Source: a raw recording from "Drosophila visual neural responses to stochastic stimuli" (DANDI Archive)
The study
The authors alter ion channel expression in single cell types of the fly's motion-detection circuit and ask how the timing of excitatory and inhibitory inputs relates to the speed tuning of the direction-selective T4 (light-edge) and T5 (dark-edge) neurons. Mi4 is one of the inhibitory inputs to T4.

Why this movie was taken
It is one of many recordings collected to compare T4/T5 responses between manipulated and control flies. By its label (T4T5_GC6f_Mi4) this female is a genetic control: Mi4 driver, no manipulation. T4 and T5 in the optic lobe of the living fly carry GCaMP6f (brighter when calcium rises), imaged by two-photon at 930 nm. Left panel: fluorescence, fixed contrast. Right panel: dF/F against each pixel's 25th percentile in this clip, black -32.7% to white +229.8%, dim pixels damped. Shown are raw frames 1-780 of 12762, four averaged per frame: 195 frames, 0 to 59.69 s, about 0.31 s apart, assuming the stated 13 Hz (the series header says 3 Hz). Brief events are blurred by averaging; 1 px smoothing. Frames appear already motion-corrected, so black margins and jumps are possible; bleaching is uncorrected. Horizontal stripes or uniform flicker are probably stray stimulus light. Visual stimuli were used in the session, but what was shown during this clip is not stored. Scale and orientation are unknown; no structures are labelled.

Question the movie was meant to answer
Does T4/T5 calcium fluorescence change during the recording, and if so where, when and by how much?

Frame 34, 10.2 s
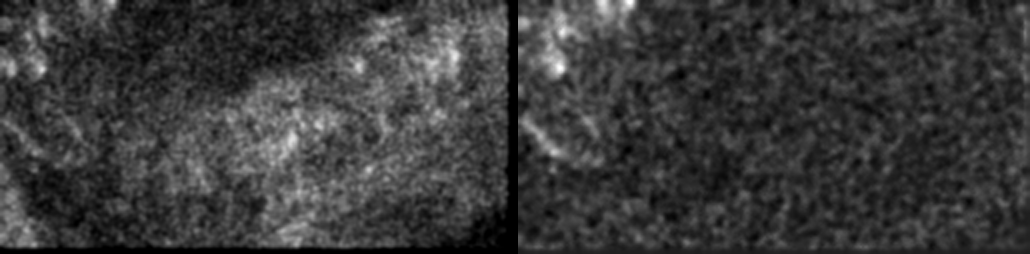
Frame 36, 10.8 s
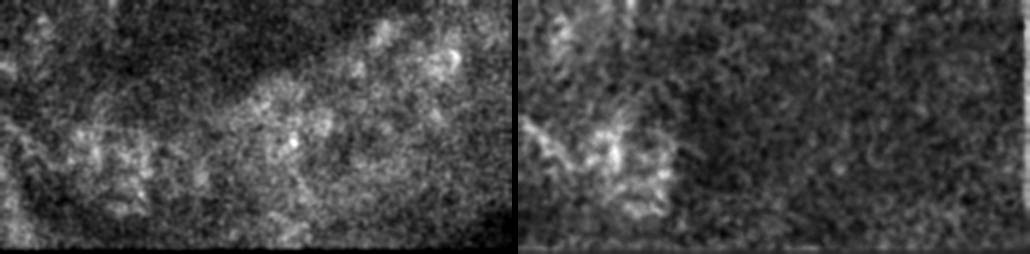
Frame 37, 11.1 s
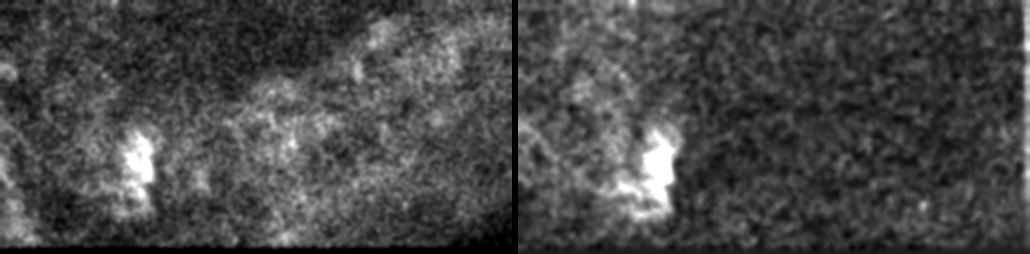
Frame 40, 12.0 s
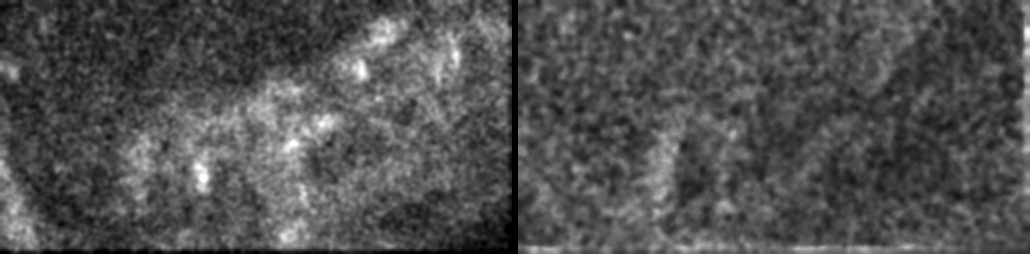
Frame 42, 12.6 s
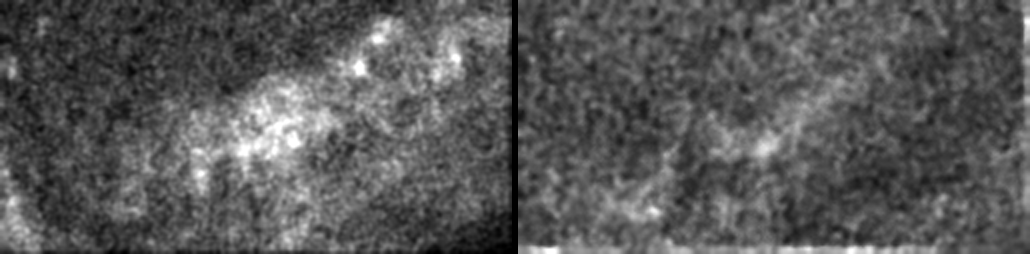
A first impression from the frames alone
Two fibres seem to follow opposite contrast polarity, whatever the travel direction. Frames: the side-border neurite is lit in runs when the even glow rises (10.2-11.1 s, 58.5-59.7 s, inward) and is faintly visible at 35.7 s (outward). I cannot find it in the two runs when the glow falls. The fine process below the band's lower end shows the reverse: it is visible at 25.5-27.1 s (inward) and 48.9-50.8 s (outward), both while the glow falls, and not clearly in rising-glow runs. Established: T4 signals light edges and T5 dark edges. Inference: these may be single T4 and T5 axons or branches, separable in a mixed-label recording. Their apparent activity in both directions is unexpected for one direction-selective cell, so each may be a bundle of several subtypes.

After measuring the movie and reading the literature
Separate fly nerve fibres signal light or dark edges
In one living fly, a thin fibre in the motion-vision centre brightened in 3 of 3 rises of stray screen light and two others in 2 of 2 falls, with the activity sweeping either way, as expected if they belong to the known light-edge (T4) and dark-edge (T5) cells.

First, what could not be tested. T4-only or T5-only flies and the full 12762 frames are not available, and no stimulus log exists, so cell identity and edge polarity are inferred.

T4 neurons report moving light edges and T5 moving dark edges. This recording labels both. The first reader saw one thin fibre lit when background glow rises and another when it falls.

The pixels support that. After registration, with each fibre measured against its own flanks, the border fibre lit in 3 of 3 rises and 0 of 2 falls; the fibre below the band lit in 2 of 2 falls and 0 of 3 rises. A third process above the band behaves like the second. The same line lights each time, and the result survives moving the masks by up to 3 px in 49/49, 49/49 and 44/49 positions. Focus looks stable, except for a lower template correlation in the third rise, and local focus was not tested.

'Whatever the travel direction' needs trimming. All three fibres respond in both directions, but unequally, by 1.5 to 2.6 to 1. A bundle of subtypes fits, but so does one cell with oblique tuning or a weak null response.

The test across flies was held out: thin regions chosen in one direction were tested in the other. Of 67 selections in five other movies, 33 kept their polarity, 3 flipped, 10 responded to both and 21 did not respond. Four of five movies contributed. Non-response is expected of direction-selective cells, but that is not shown here.

Several measurements cut the other way. Among 53 active random lines, 32 responded to both polarities. Whole-field correlations do not show a polarity split. Several hand-traced fibres in other flies are only preferring. The automatic search missed the border fibre. With five passes, a circular-shift test cannot give a small p value.

Could the data handling have made it? This is a single imaging plane, so no projection is involved, though an out-of-focus neighbour could add light. Averaging four frames blurs timing but cannot create polarity. The excerpt is the real risk: five passes can make a merely preferring fibre look exclusive.

The biology is known. T4 and T5 edge selectivity is established, and PMC13211874 sorts single T4 and T5 terminals from calcium movies by their edge responses. Another study notes that weakly directional regions probably hold several cells. What remains is only the location, thin processes outside the band. The source paper could not be opened. The observation is real in this fly; the T4/T5 reading is likely (about 0.8, inferred); the result is ordinary.

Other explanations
1. Stray light or display scaling (<0.03): even glow cancels in ribbon minus flank and the signal has the fibre's shape.
2. Image displacement or focus (0.05): in-plane shifts under 2 px; band template correlation 0.876 (R1), 0.892 (R2), 0.884 (F1), 0.871 (F2) against 0.871-0.887 quiet, but lower, 0.847, in R3, which is one of A's three rises. That control is on the right of the band; focus local to the fibres was not tested.
3. Selection and few passes (0.06): fibres were picked after viewing, and of 53 active random lines 21 are exclusive. The held-out test in other flies argues against chance, though 21 of 67 selections did not respond and 10 responded to both.
4. Another labelled ON or OFF cell type (0.06): I could not read the source Methods for the driver.
5. Bundle against single cell: about 0.5 each, unresolved.

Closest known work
Nearest, opened by passages: PMC13211874. Same: GCaMP6f in T4/T5, ON and OFF edges in four directions, automatic extraction of single T4 and T5 axon terminals by contrast and direction selectivity (CSI threshold 0.5 for receptive-field mapping). Different: axon terminals, not thin fibres outside the band. Left as new: only the location, thin processes outside the band, which is not a new principle.
PMC7069908 (opened by passages; review citing Maisak et al. 2013): T4 responds to ON edges with little or no OFF response, T5 the reverse. Different: cell-type-specific drivers.
PMC10673857 (opened by passages): T4 regions prefer ON and T5 OFF edges; some regions are not directional, 'so ROIs likely represent multiple cells', the same bundle argument. Different: dendrites.
PMC5047565 (opened by passages): direction maps of T4/T5 terminals with gratings; no light/dark split in the passages seen.
PMC8371135 (opened by passages): contrast-opponent inputs to T5; background.
PMC5582866 (not opened, abstract): directional mechanism in all T4/T5 subtypes.

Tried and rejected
Long B mask reaching y 200: false rise peak from the neighbouring column, so shortened.
Faint line in frames 80-96, tested as a possible falling-glow response of A: z up to 6.6 in the first fall, absent in the second, and about 30 px away; not counted as A.
Whole-field pass correlations: R1-F1 is as high as or higher than R1-R2 in five of six movies, so they do not support a field-wide polarity split.
Hand-picked fibres in other movies: several are only preferring. rec_15983335 rise fibres also reach 4.6-8.2 sd in falls; rec_15983330 'fall1' reaches 7.7 sd in one rise; rec_15983330 'rise2' is weak (about 3 sd); rec_15982720 'fall1' has 2.9 sd in one fall and peaks outside passes; most rise traces are weak in the short third rise.
Automatic thin-region search did not rediscover A: 0 rise-selected and 1 fall-selected thin region in the main movie.
Compact regions in all six movies: 207 same polarity, 30 flipped, 55 both, 325 no response.
Circular-shift test: too few passes to give a small p value.
Longer dark-fibre persistence: variable, not pursued.

